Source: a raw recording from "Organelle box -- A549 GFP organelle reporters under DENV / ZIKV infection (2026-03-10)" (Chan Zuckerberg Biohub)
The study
Live A549 human lung adenocarcinoma cells, each well carrying one GFP-tagged organelle marker, were imaged in 3D every 6 h on a spinning-disk confocal, in two uninfected replicate wells, a Dengue-virus-infected well and a Zika-virus-infected well. It is a collection of many fields for comparing organelles across conditions.

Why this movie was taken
It is one of 32 uninfected control fields with this marker (wells A1 and B1; this one is A1). Nobody chose it for what it shows. Left panel: GFP-tagged NPM1, a nucleolus marker, as the archive's maximum projection, which may not span the cells' whole depth; gamma 0.7, and the brightest parts can saturate. Right panel: the same field in label-free phase, one plane, reconstructed from brightfield. 0.353 µm per pixel. There are only 4 frames, at 0, 6, 12 and 18 h after the first frame, so cells can move, divide or detach unseen between them. No virus was added to this well; in infected wells filming began a few hours after virus addition. No correction for bleaching, drift or focus was added. Contrast is fixed across the movies with this marker. Fields of one well may overlap and are not independent replicates.

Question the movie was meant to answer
Without virus, what do the NPM1 signal and the cells' number, shape and position look like over 18 h, as a baseline for the infected wells?

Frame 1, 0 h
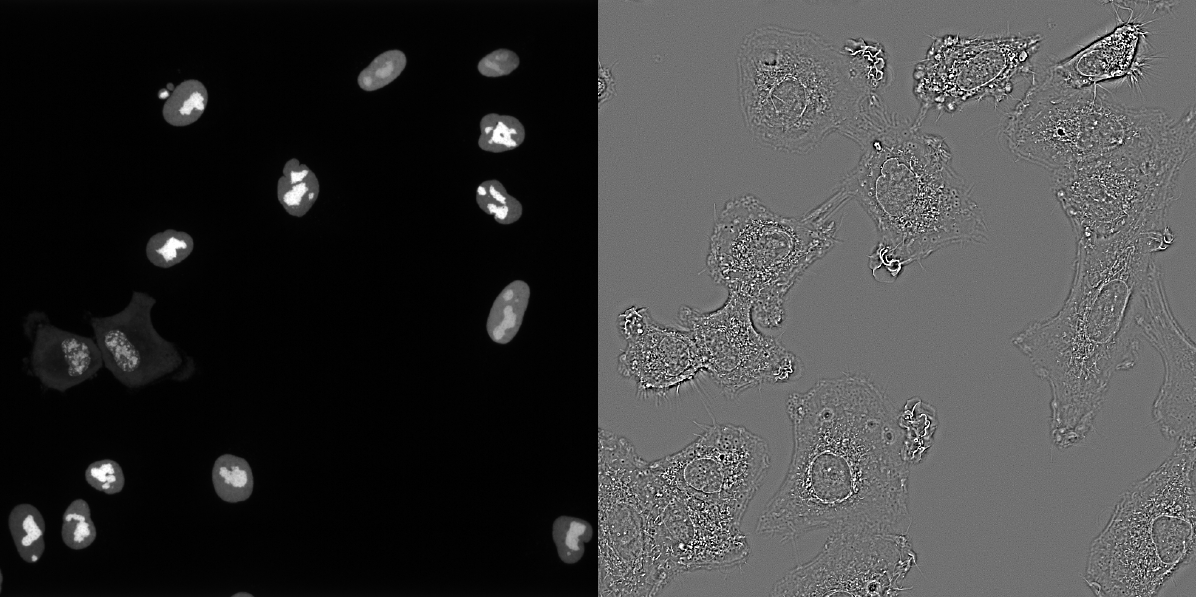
These A549 cells carry GFP-tagged NPM1, an abundant protein of the nucleolus's granular component, where ribosomal subunits are assembled. In other work, NPM1 condenses with ribosomal RNA and proteins (PMC4786410) while exchanging with a nucleoplasmic pool, so its pattern reports nucleolar organisation. With no virus added, this field asks how much that pattern, and cell number, shape and position, vary on their own over 18 h.

The culture is sparse, and most of its cells are spread, with broad thin margins, some ruffled edges and room to migrate and divide. Two cells at the top are contracted instead, one of them covered in small blebs around a smooth, intact nucleus. Fifteen nuclei lie wholly in view. Most hold one or a few large, lobed nucleoli at least four times brighter than the nucleoplasm, the usual interphase arrangement. Three, including those of both contracted cells, share NPM1 differently: their nucleoplasm is among the brightest and their nucleoli only about twice as bright, so expression level alone does not explain the variation. One nucleus has two small NPM1-positive bodies beside it, one bright and one dim, possibly micronuclei or buds.

Two neighbouring cells differ: NPM1 forms many small granules across each small nucleus, and faint signal fills the cytoplasm. They are probably sisters just out of mitosis. Nucleoli normally disassemble at division, then NPM1 is reimported and gathers through prenucleolar bodies. The division itself was not filmed, and nucleolar stress is a less likely alternative; consolidation into large nucleoli by 6 h would favour mitotic exit.

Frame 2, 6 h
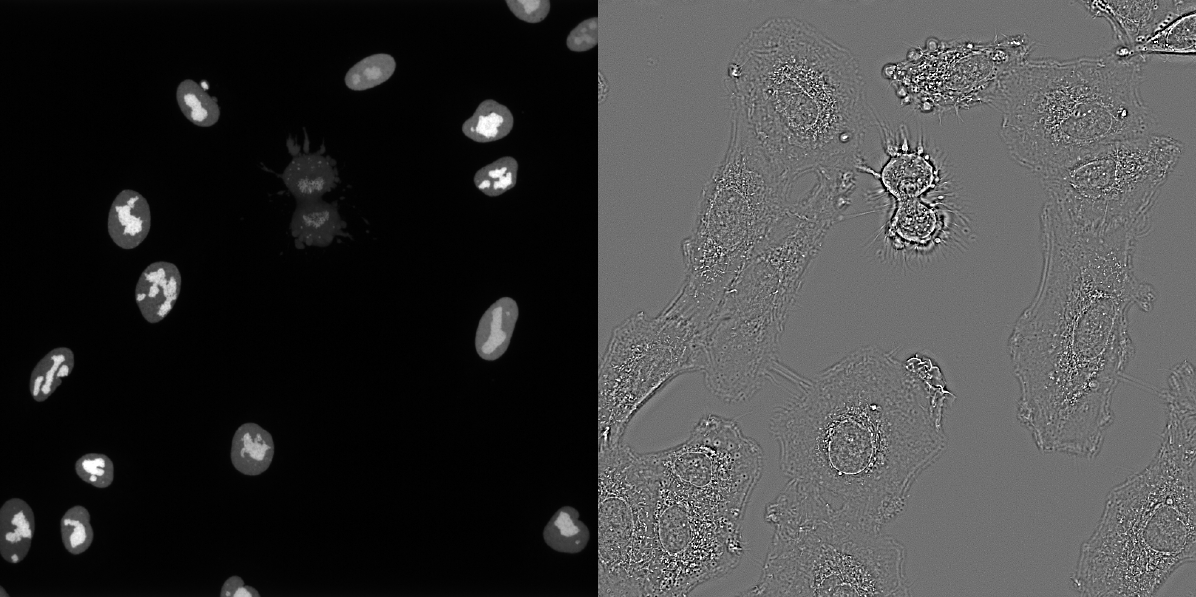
One cell is now finishing division while the two granular cells have apparently completed nucleolar reassembly. The dividing cell, probably the one with bright lobed nucleoli nearby at 0 h, has rounded up and pinched into two daughters, with blebs and retraction fibres still marking its former spread area. Its NPM1 is spread through the cytoplasm, with irregular signal over each daughter's chromosome mass and small cytoplasmic foci. This fits late anaphase or telophase: in other cells, NPM1 joins the layer coating mitotic chromosomes (PMC4032110), and nucleolus-derived foci containing it appear in the cytoplasm once chromosomes separate (PMC3347620).

No finely granular nuclei remain where the presumed sisters were. Three nuclei in that region all hold large, bright, irregular nucleoli and little visible cytoplasmic NPM1, which supports mitotic exit over stress. All three are now larger (about 170 to 250 µm²) than either granular nucleus was (about 100 to 115 µm²), as expected when a daughter nucleus expands in G1. Movement during the gap leaves uncertain which two are the sisters.

Most other nuclei keep their nucleolar pattern with modest reshaping and drift, and the two small NPM1-positive bodies still sit beside the same nucleus. The contracted cell at the top is still blebbing, with its nucleus and faint nucleoli unchanged, so the blebbing is not a rapid prelude to death.

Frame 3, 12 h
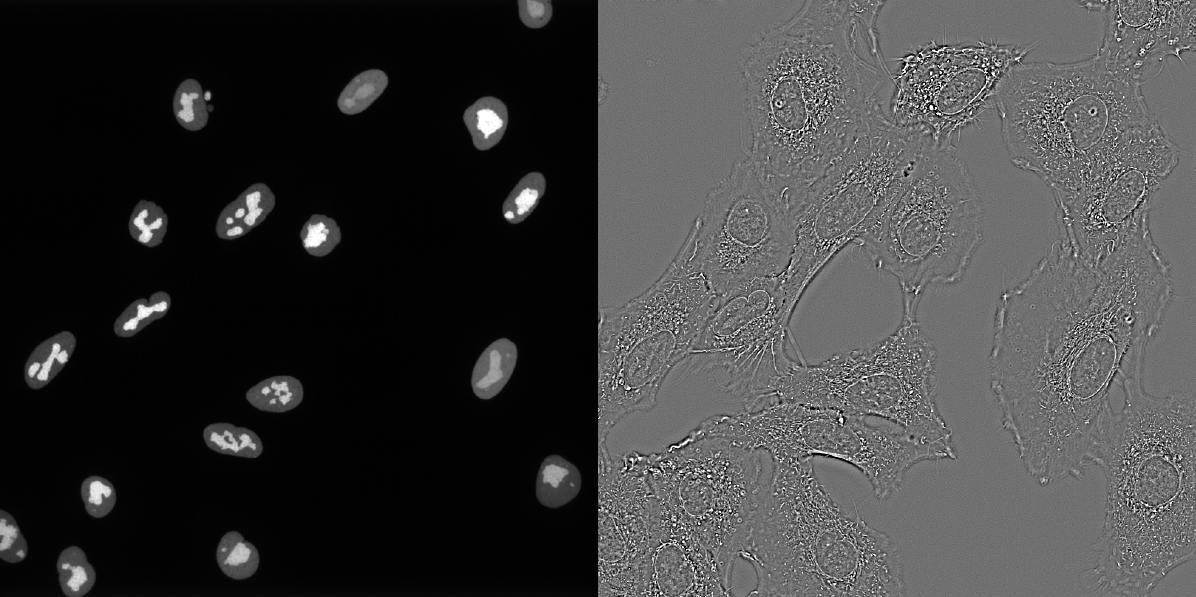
The cell caught dividing at 6 h has apparently produced interphase daughters. Five nuclei with bright, well-formed nucleoli now occupy the area that held three interphase nuclei and the dividing pair, and two spread cells lie where it had rounded up. This fits dephosphorylation and reimport of NPM1 as ribosomal RNA synthesis restarts. One of those two cells, with a compact nucleolus in a nucleus of about 150 µm², is probably a daughter. The other is less certain: its long nucleus, holding four separate nucleoli, is about 240 µm², larger than the presumed mother's at 0 h, so it may be a neighbour that moved in about 40 µm while the second daughter is one of the smaller nuclei nearby.

A second division was probably missed. The broad, flat cell below, with one dim-nucleolus nucleus, is replaced by two narrower adjoining cells whose nuclei share that modest NPM1 level. One holds three separate nucleoli and the other a single, perforated, branching mass, as expected for sisters whose nucleoli may still be merging. A migrating neighbour is less likely.

About 18 nuclei are now in view, three of them cut by the edge, and one left at the edge. Other nucleoli mainly reshape as their nuclei move, elongate or indent. The two NPM1-positive bodies beside one nucleus persist, still one bright and one dim. The contracted cell at the top now has a smoother outline with few blebs, so its blebbing can subside without the cell dying.

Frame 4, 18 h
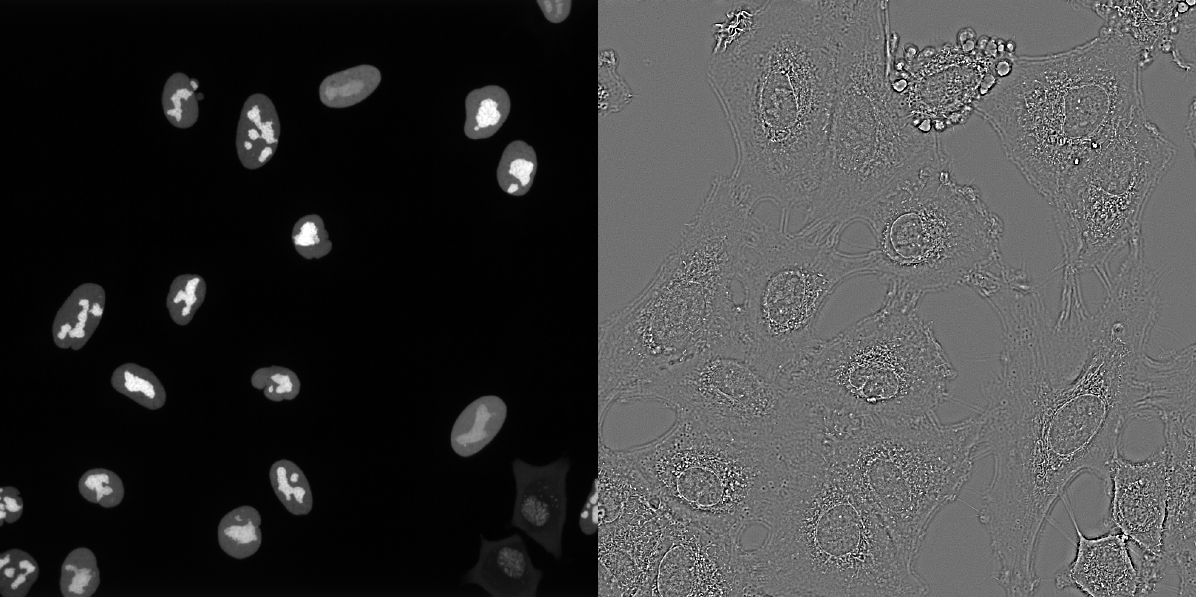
A third division is now evident, close to the state seen at 0 h but slightly less advanced. Where one broad, flat cell held a single nucleus with a well-formed nucleolus, two small, angular, touching cells now lie, with dim, granular nuclear NPM1, faint cytoplasmic signal and, in one, small cytoplasmic foci. They are probably its daughters in late telophase or early G1, before NPM1 has fully returned to nuclei and nucleoli: their nuclei are only about 70 µm² and are less enriched over the cytoplasm than those of the 0 h pair. Mitosis itself fell between frames, and daughters of a neighbour from outside the field cannot be excluded.

The sisters presumed at 12 h now hold more compact nucleoli, each one large mass plus one small body. The perforated and branching outlines have filled in, fitting gradual merging and rounding of nucleolar material and weakly supporting division over migration; in other human cells, fusing nucleoli take hours to round up (PMC6879204). One nucleus is also deeply notched. About 21 nuclei are in view, five of them cut by the edge, so division and movement both affect the count.

The contracted cell at the top is blebbing again, now with large blebs. Its nucleus has enlarged to about 240 µm² from about 180 at 12 h but stays smooth, and its nucleolar NPM1 is as faint relative to the nucleoplasm as before. Stress or early death is possible, but nuclear fragmentation is not visible; return of blebs after a quieter frame fits fluctuating cortical contractility better. The nucleus with two small NPM1-positive bodies still has them.

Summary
NPM1 follows the nucleolar cycle. In interphase it concentrates in the granular component, where ribosomal subunits are assembled. At division the nucleolus comes apart and NPM1 spreads through the cell, then daughters reimport it and rebuild nucleoli. Here that cycle was sampled in different cells and never followed continuously.

At 0 h two probable sisters had granular nuclear NPM1 and faint cytoplasmic signal, and by 6 h no such nuclei remained there. At 6 h a neighbour was in late anaphase or telophase, with dispersed NPM1, and by 12 h the area held only interphase nuclei with bright nucleoli, although which two are its daughters is uncertain. A broad, flat cell probably divided between 6 and 12 h, leaving branched or fragmented nucleoli that were more compact at 18 h. Another probably divided between 12 and 18 h, giving two small cells slightly less advanced than the 0 h pair. Nucleolar rebuilding therefore appears to fit within one 6 h interval, with further compaction afterwards. Meanwhile, cells spread and migrated, and the covered area rose from roughly half to three quarters of the field.

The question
This movie answers it partly. All four frames show that uninfected interphase nuclei usually hold one to several compact or lobed nucleoli over a dimmer nucleoplasmic pool. A few instead keep a bright nucleoplasm and nucleoli only about twice as bright; two of these stayed in view for all 18 h, and similar nuclei occur in other uninfected fields. Diffuse or granular NPM1 occurs without virus and fits division (0, 6, 18 h). Neither pattern should be scored as infection by itself. Counting nuclei cut by the edge, the total rose from 17 to 21, but nuclei wholly in view only from 15 to 16, so movement across the edges matters as much as division. Most cells stayed spread, and no death is clearly shown, though one cell blebbed. One field at 6 h spacing cannot give division or death rates or nucleolar timing, and saturation limits intensity comparisons.

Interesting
1. The top cell was contracted and blebbing at 0 and 6 h, looked smoother at 12 h, and blebbed strongly at 18 h. Its nucleus stayed intact and grew from about 160 to 240 µm², and its weak nucleolar contrast was present from the start and barely changed. That argues against rapid apoptosis and could mean fluctuating cortical contractility or chronic stress. Confidence is high for the behaviour and low for the cause. Test with minute-scale imaging, a caspase reporter and ROCK inhibition.

2. Two NPM1-positive bodies, one as bright as a nucleolus and one no brighter than nucleoplasm, stay beside one nucleus in all frames. They could be micronuclei or buds, only the brighter carrying a nucleolus-organising chromosome region. Confidence is high that they persist, low about identity. Test with DNA and lamin stains, rDNA FISH and 3D views.

3. Low nucleolar enrichment of NPM1 seems to be a lasting property of particular cells: in two nuclei the nucleolus stayed about 1.7 and 2.1 times the nucleoplasm for 18 h, against a typical value above 4. Stress can move NPM1 to the nucleoplasm (PMC5133708), but only one of these two cells blebbed and the other stayed flat, so lower ribosomal RNA synthesis, ploidy or the amount of tagged protein may matter more. Confidence is high for persistence and low for cause. Test with labelling of new ribosomal RNA, staining for total NPM1 and DNA content in the same cells.

